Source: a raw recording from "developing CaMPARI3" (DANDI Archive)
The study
CaMPARI is a fluorescent calcium sensor that violet light converts permanently from green to red while calcium is high. Its fluorescence also dims reversibly on binding calcium, the opposite sign to GCaMP. To develop CaMPARI3, the authors expressed CaMPARI1 and candidate variants in mice with viral vectors and compared them by two-photon imaging of living visual cortex.

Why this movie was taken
It is one of many recordings made to compare variants. Mouse phpV18-1 (P60) expresses CaMPARI1 variant 18 from a PHP.N-capsid virus injected retro-orbitally; imaging at 950 nm, 120 µm deep by the recording's name, during visual stimulation (type and timing not stored). Left: fluorescence; active neurons get darker. Right: same area, fall below each pixel's 85th percentile in this clip, in noise units, so dimming (a calcium rise) is white. Clip 0 to 59.6 s, 0.4 s per frame (12 raw frames averaged), smoothed in time and space. A 172x172 px crop of a 512x512 field, enlarged 2-fold; crop and excerpt were picked using the authors' activity traces, so not a random sample. Scale not recorded. No motion or bleaching correction; faint flickering mottle is noise, and movement, bleaching, stray light or vessel shadows can also show.

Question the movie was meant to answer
Does the fluorescence of this variant change during visual stimulation, and if so where, when and for how long?

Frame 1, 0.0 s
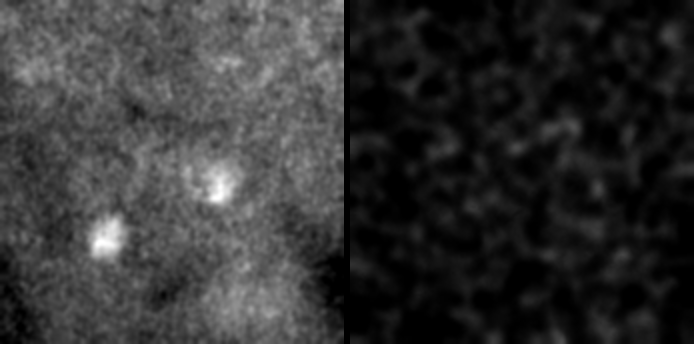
These are neurons of the mouse visual cortex, about 120 µm down and so probably in upper layer 2/3, making CaMPARI1 variant 18 from a viral gene. Two cell bodies stand out as bright, compact spots because they hold much sensor, little calcium, or both. The even haze around them is probably neuropil, the mesh of dendrites and axons that also carries the sensor, and the dark patches toward the lower edges may be vessels or their shadows.

In cortical neurons generally, visual drive arriving from the thalamus and from neighbouring cells triggers spikes. These open voltage-gated calcium channels, and pumps and exchangers then clear the calcium over roughly a second or less. CaMPARI joins a photoconvertible fluorescent protein to calmodulin and a calmodulin-binding peptide, so calcium binding dims it until calcium is released. No violet light is mentioned for this clip, so the readout here is that reversible dimming, and the test is whether it is large enough to see in single cells.

At the start both somata are near their bright level and neither shows a cell-shaped calcium rise. The tissue is not fully at rest, though: mottle covers the dimming map, and the haze averages 4 to 5% below its bright level. That could be a weak neuropil calcium rise already under way, the tail of an earlier one, or a small loss of light. The stimulus timing is unknown.

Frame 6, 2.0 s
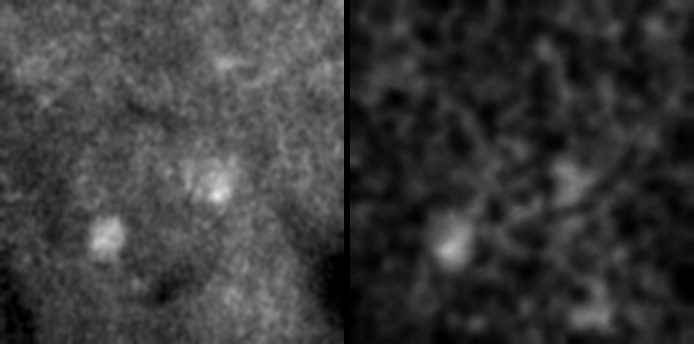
Both neurons now dim together, the first change that looks like a calcium response. The two somata fall side by side until about 1.2 s, each by roughly 16%. The lower-left soma then keeps dimming, to 20% at 2.0 s, and forms a cell-sized patch in the dimming map, whereas the more central soma peaks at 1.2 to 1.6 s and is already easing. A weaker patch in the haze near the lower edge, over no obvious soma, is probably neuropil.

The dimming of the surrounding haze is already growing at 0.4 s, peaks near 9% at 1.2 s and then eases slightly while the lower-left soma deepens. This could be shared input activating dendrites and axons, with calcium then building up in the soma over repeated spikes, but temporal smoothing makes that order uncertain. A stimulus may have started, though none is marked.

A slight focus change could also contribute, since the dark cleft above the cells softens at the same time, although the tissue barely shifts sideways. Early bleaching would dim the cells too. Recovery of brightness in place would favour calcium.

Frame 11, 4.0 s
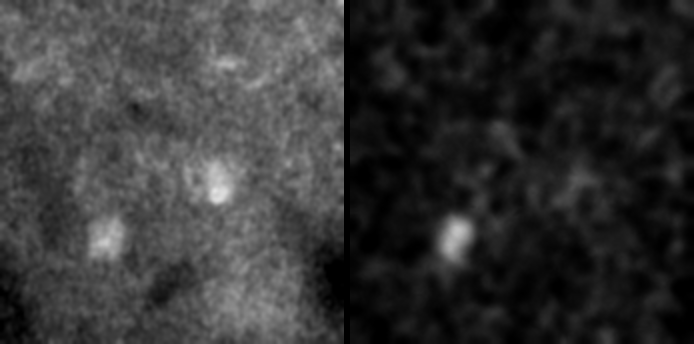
The two neurons now part ways: the lower-left cell keeps its calcium high while the central cell dips and then rises again. The lower-left soma stays 20 to 21% dimmed through 4.0 s and fills a compact, soma-shaped patch, so the response has lasted about 3 s since it emerged. The central soma recovers from 12% dimming at 2.4 s to 7% at 3.2 s, little below the haze, then dims again to 10% at 4.0 s. The neuropil patch near the lower edge has faded almost to the level of the haze by 3.6 s, and the haze itself settles at about 5%.

Both cells carry the same sensor, so slow calcium release from it does not easily explain the difference. The lower-left neuron is probably still firing, perhaps because the stimulus suits its tuning, although a higher sensor level could also buffer calcium and slow its clearance. The central cell's second dip, beyond that of the haze, may be a further small bout of firing, though its patch is faint.

Fading elsewhere argues against uniform bleaching. It does not exclude local bleaching or a slight focus shift at the lower-left soma, which has yet to recover; the dark clefts still change subtly.

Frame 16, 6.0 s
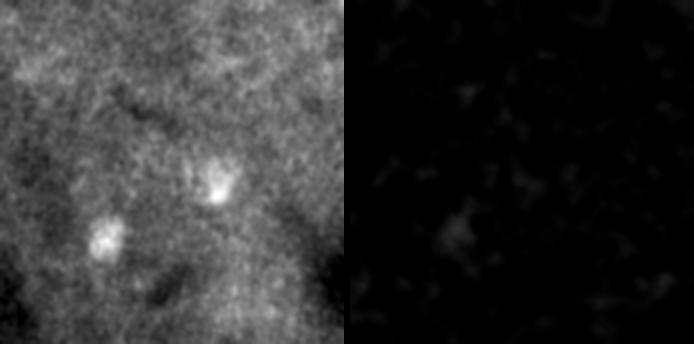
The lower-left neuron is now clearing its calcium, and its sensor regains brightness. Dimming holds at 21% until about 4.4 s, then falls to about 7% at 6.0 s as the soma brightens in place, passing halfway after about 1.3 s. The response has therefore lasted roughly 4 s. Firing probably slowed or stopped near 4.4 s, letting pumps and exchangers outpace calcium entry; the decline combines that clearance with calcium release from the sensor and temporal smoothing. This reversal rules out bleaching as the main cause.

The central soma's second, smaller dimming peaks at 11% at 4.4 s, when the lower-left cell is also near its maximum, and then fades, leaving about 3% at 6.0 s. In the dimming map it is an elongated streak along one flank, so it could include a process or a slight shift as well as the cell body.

The background mottle fades too, perhaps as neuropil activity falls. The dark cleft above the cells sharpens a little again, so tissue returning to its earlier focus could add to the recovery. A repeat response without cleft changes would separate these.

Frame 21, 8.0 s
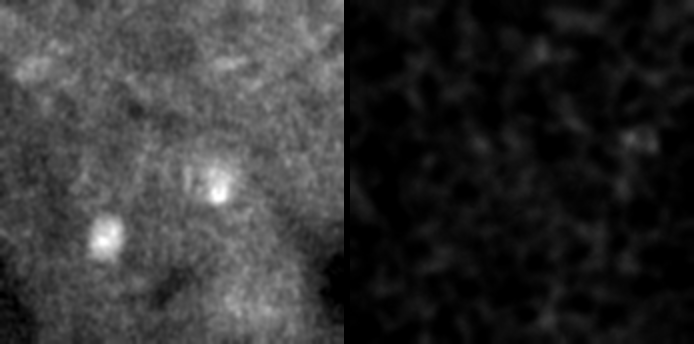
The lower-left neuron finishes clearing its calcium: its last trace of dimming is gone by about 6.8 s, and its soma is brightest at 7.2 s. Regaining full brightness shows that the sensor's calcium response reverses in this cell. The central neuron is also at its bright level by then, so both somata are probably at or near resting calcium.

The surrounding tissue then dims weakly, beginning in scattered spots at about 7.6 s and reaching about 4% across the field by 8.0 s. The somata fall by a similar 3 to 5%, with no patch of their own in the dimming map. A small patch in the haze to the right of the central soma leads, already 8% dimmed at 7.6 s and 11% at 8.0 s, and may be local neuropil. The widespread change resembles the one at 0.8 to 1.2 s that came with the first response, so shared input could again be raising calcium in dendrites and axons.

A small drop in excitation, or more blood absorbing the light, would also dim the field, but uniform light loss would not make one small patch lead. The cleft above the cells changes little here, so movement is not an obvious cause. Soma-shaped dimming next would favour a second neural response.

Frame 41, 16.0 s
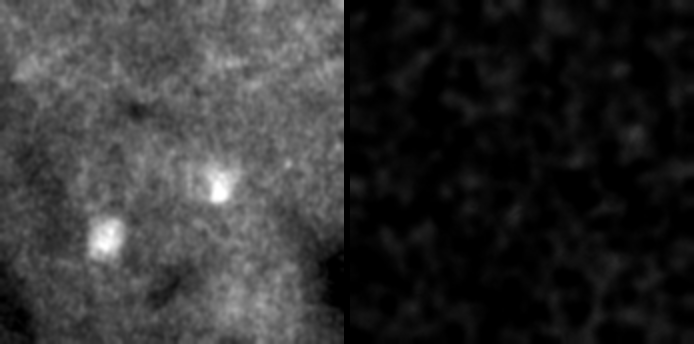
The lower-left neuron responds a second time and recovers again, the soma-shaped event that would favour calcium. As the weak tissue-wide dimming reaches its 8% peak near 9.2 s, the soma is already 18% dimmed; it deepens to 26% at 10.8 to 11.2 s, is still about 11% down at 13.2 s and is bright again by about 14.8 s. Probably a burst of spiking opened calcium channels again, then slowed so pumps and exchangers could catch up. The roughly 4 s duration and 8 s spacing resemble the first event and suggest repeated stimulus drive, though timing is unknown. The dark cleft remains distinct when the soma is darkest, weakening the focus-shift explanation.

The central neuron dims modestly, by about 12% at 10.4 s when the haze is 7% down, so it is probably less driven. It recovers sooner, by about 12.8 s. By 14.8 s both somata are bright and the field has almost no dimming, fitting low calcium in somata and neuropil, although light drift could alter the haze. At 16.0 s weak widespread dimming returns, including a recurrent spot right of the central soma, perhaps local neuropil, as before the second response.

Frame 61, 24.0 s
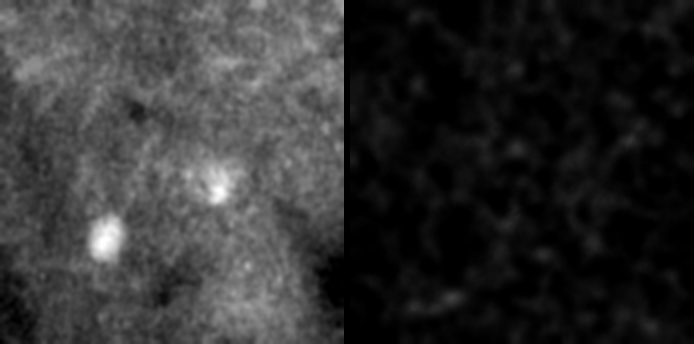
The lower-left neuron goes through a third calcium rise and recovery, about 8 s after the second, so repeated stimulus drive now looks more likely than chance bursting, though no stimulus times are available. At 17.2 s dimming covers most of the tissue without singling out this soma. By 18.8 s the soma carries a strong, cell-shaped patch, which weakens at 20.0 s, is barely visible at 21.2 s and is gone at 22.8 s as its brightness returns. Spiking probably raised somatic calcium after shared input reached the neuropil, then slackened so clearance won.

The early dimming largely spares the dark cleft between and below the two somata. This suggests the signal follows sensor-bearing neuropil and argues against a drop in stray light alone, though a proportional fall in excitation remains possible.

The central soma forms no clear patch of its own, consistent with weaker drive or different tuning. Weak, scattered dimming resumes at 24.0 s, perhaps the start of another cycle.

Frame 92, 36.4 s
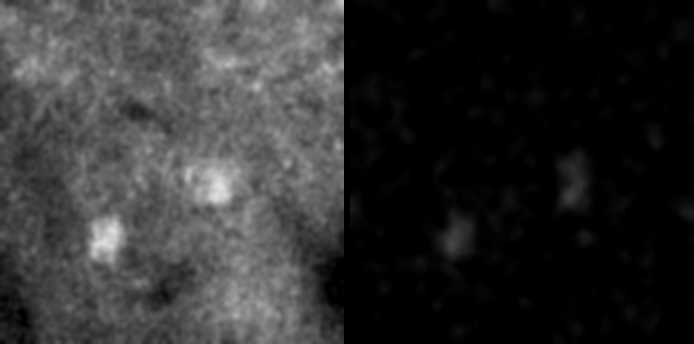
The two neurons pass through two more calcium rises, and the balance between them changes. In the fourth response the central neuron leads: at 24.8 s it is 15% dimmed against 10% in the lower-left soma, and it peaks at 18% near 25.6 s, its strongest response so far. The lower-left neuron then overtakes it, deepening to 30% at 27.6 s, also its largest. At 28.4 s it is still strongly dimmed with a weaker patch in the central cell, and both are clear by 30.4 s. After a quiet tissue state at 31.2 s, weak widespread dimming returns at 32.4 s, keeping the roughly 8 s rhythm. By 33.6 s both somata respond about equally, at 15 to 17%, and hold there until about 35 s. For the lower-left cell that is little more than half its previous response, while the central cell loses little. Both are clearing calcium at 36.4 s, though neither has fully recovered.

A change in one cell without the other supports different tuning over a shared rise and fall in drive. Mouse visual neurons often prefer particular orientations or directions, so the stimulus probably changed between cycles, although trial-to-trial variability or brain state could also shift the balance. A uniform excitation change cannot explain it; a slight focus shift could still contribute.

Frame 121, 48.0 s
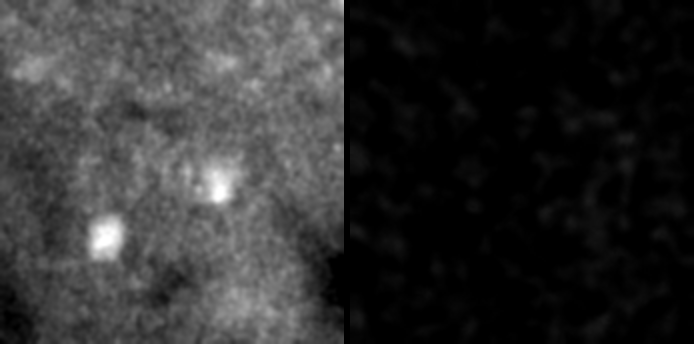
The central neuron now dominates for the first time: in the sixth cycle it responds about as strongly as in the fifth, while the lower-left cell's response shrinks further. Weak dimming spreads through the neuropil at 40.0 s and is strongest at 40.8 s; the central soma is already 14% dimmed at 40.4 s, ahead of the lower-left one. It stays near 13 to 15% as the neuropil settles, so its patch is clearest at about 43 s, then fades through 44.8 s and is gone by 46.0 s. A faint streak below it at 43.2 s may be a dendrite.

The lower-left soma is not silent, but dims only about 9% between 41 and 43 s, when the haze is 4 to 7% down and about a third of its fourth response. It probably fires little. With the dark cleft also distinct at 43.2 s, uniform light loss or a focus shift is a poor explanation. The two cells probably prefer different stimuli, perhaps orientations or directions.

By 46.0 to 47.2 s the whole field is bright and free of dimming, and the lower-left soma is at its brightest so far, fitting low calcium, although light drift could add. Scattered dimming at 48.0 s may open another 8 s cycle.

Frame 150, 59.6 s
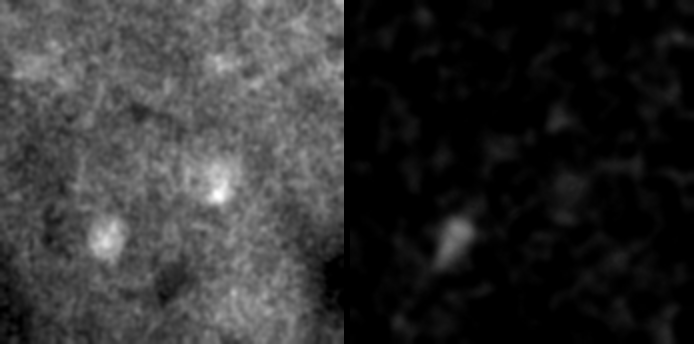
The lower-left neuron regains a clear calcium response in the eighth cycle, after a weak one in the seventh. In the seventh, the central soma dims by 15% at 49.6 s, much as in the fifth and sixth, while the lower-left soma reaches only 12%. Both ease near 51.2 s and dip again at 52.0 s, perhaps a second bout of firing, when the lower-left one forms only a faint, irregular patch; both have recovered by about 54 s. Widespread neuropil dimming returns by 55.6 s, the central soma stands out at 56.8 s and the lower-left at 57.6 s. The lower-left cell then dominates, reaching 16 to 17% at 58.8 s and holding to 59.6 s, while the central cell has fallen from 13% to 6%.

This return argues against bleaching, sensor loss or lasting run-down as the cause of its weak cycles. Tuning to a changing stimulus, perhaps direction, remains likely, though brain state could contribute.

This variant therefore reports reversible calcium rises in single somata, lasting roughly 4 s when strong and recurring about every 8 s. The clip ends before this last recovery. So regular a rhythm fits a repeating stimulus, but without stimulus times visual locking remains an inference.

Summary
Layer 2/3 neurons, by depth, carry CaMPARI1 variant 18, which dims while calcium is bound. Spiking admits calcium through voltage-gated channels and pumps and exchangers then remove it, so each dimming and recovery probably reports a bout of firing.

The tissue passes through eight cycles, 8 s apart, the first already starting at 0 s. Each begins with a 6 to 9% dimming across the field, probably neuropil activated by shared input, before the lower-left soma reaches its full response. That neuron dims by about 21, 26, 19 and 30% in cycles 1 to 4 (about 1–6, 8–14, 17–21 and 25–30 s), most strongly at 27.6 s. It falls to 17% in cycle 5 (32–37 s), 9% and 12% in cycles 6 and 7 (40–53 s), and is back to about 16% at 59 s. The central neuron varies less: 16, 12 and 9% in cycles 1 to 3, a maximum of 18% at 25.6 s in cycle 4, where it leads, then 13 to 15%. Between bouts both somata regain brightness, consistent with calcium clearance.

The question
Yes for change, where and how long; probably for stimulus drive. Single somata dim and recover repeatedly. The strongest, most localized changes are in the lower-left soma, lasting about 4 s (4.0, 10.8, 18.4, 27.6 and 58.8 s). The central soma changes more weakly, most at 25.6 s and clearly at 35.2 and 43 s, and the haze dims most in the first 1 to 2 s of each cycle, then recovers gradually. Quiet frames such as 6.8, 14.8, 31.2 and 46.0 s show recovery.

Bleaching, uniform light loss and movement do not readily explain somata that respond independently and reversibly in tissue that barely shifts. No stimulus log is available, but four other recordings of the set, three of them from other mice, show field dimming with a similar period of about 8 s and nearly the same phase counted from the start of recording, as a common stimulus schedule would give. A related CaMPARI study showed gratings drifting in eight directions for 4 s, with 4 or 8 s of grey between, five times over (PMC9871923); with 4 s of grey that would fill this recording's 321 s (at 30 frames per second). Visual locking is therefore likely, not proven. The crop was chosen for activity, so it cannot show how common responses are.

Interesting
1. The balance between the two neurons changes between cycles: the lower-left response varies threefold, with a minimum in cycles 6 and 7, while the central one is flatter. If eight directions were shown in fixed order, these eight cycles would be one pass through them, and the cells would differ in tuning. This is moderately likely, but each cycle is a single trial and the order is a guess. Comparing the repeats within the full recording, with logged directions, would test it.

2. Widespread dimming reaches half its depth 0.3 to 1.1 s before the lower-left soma does, but usually only 0.1 to 0.4 s before the central one, and it returns at similar size even when the lower-left cell barely responds. In mouse layer 2/3, neuropil responses to gratings are more reliable than those of cells (PMC5519560), which fits. Blood is the main rival: gratings also dim calcium-insensitive GFP in this layer under two-photon imaging (PMC12119086). I am moderately confident in the order, less in the cause. Imaging a calcium-insensitive fluorophore, faster and unsmoothed, would separate them.

3. Strong somatic responses last about 4 s, then recover halfway in 1.3 to 2.1 s. Sustained firing during a 4 s stimulus could explain the duration. Purified CaMPARI1 releases calcium with a half-time near 2.4 s (rate 0.29 per second, PMC6202339), so variant 18 may release it somewhat faster, although temperature and the cell differ from the test tube. Confidence is low; recording spikes from the same cell while varying stimulus duration would decide.

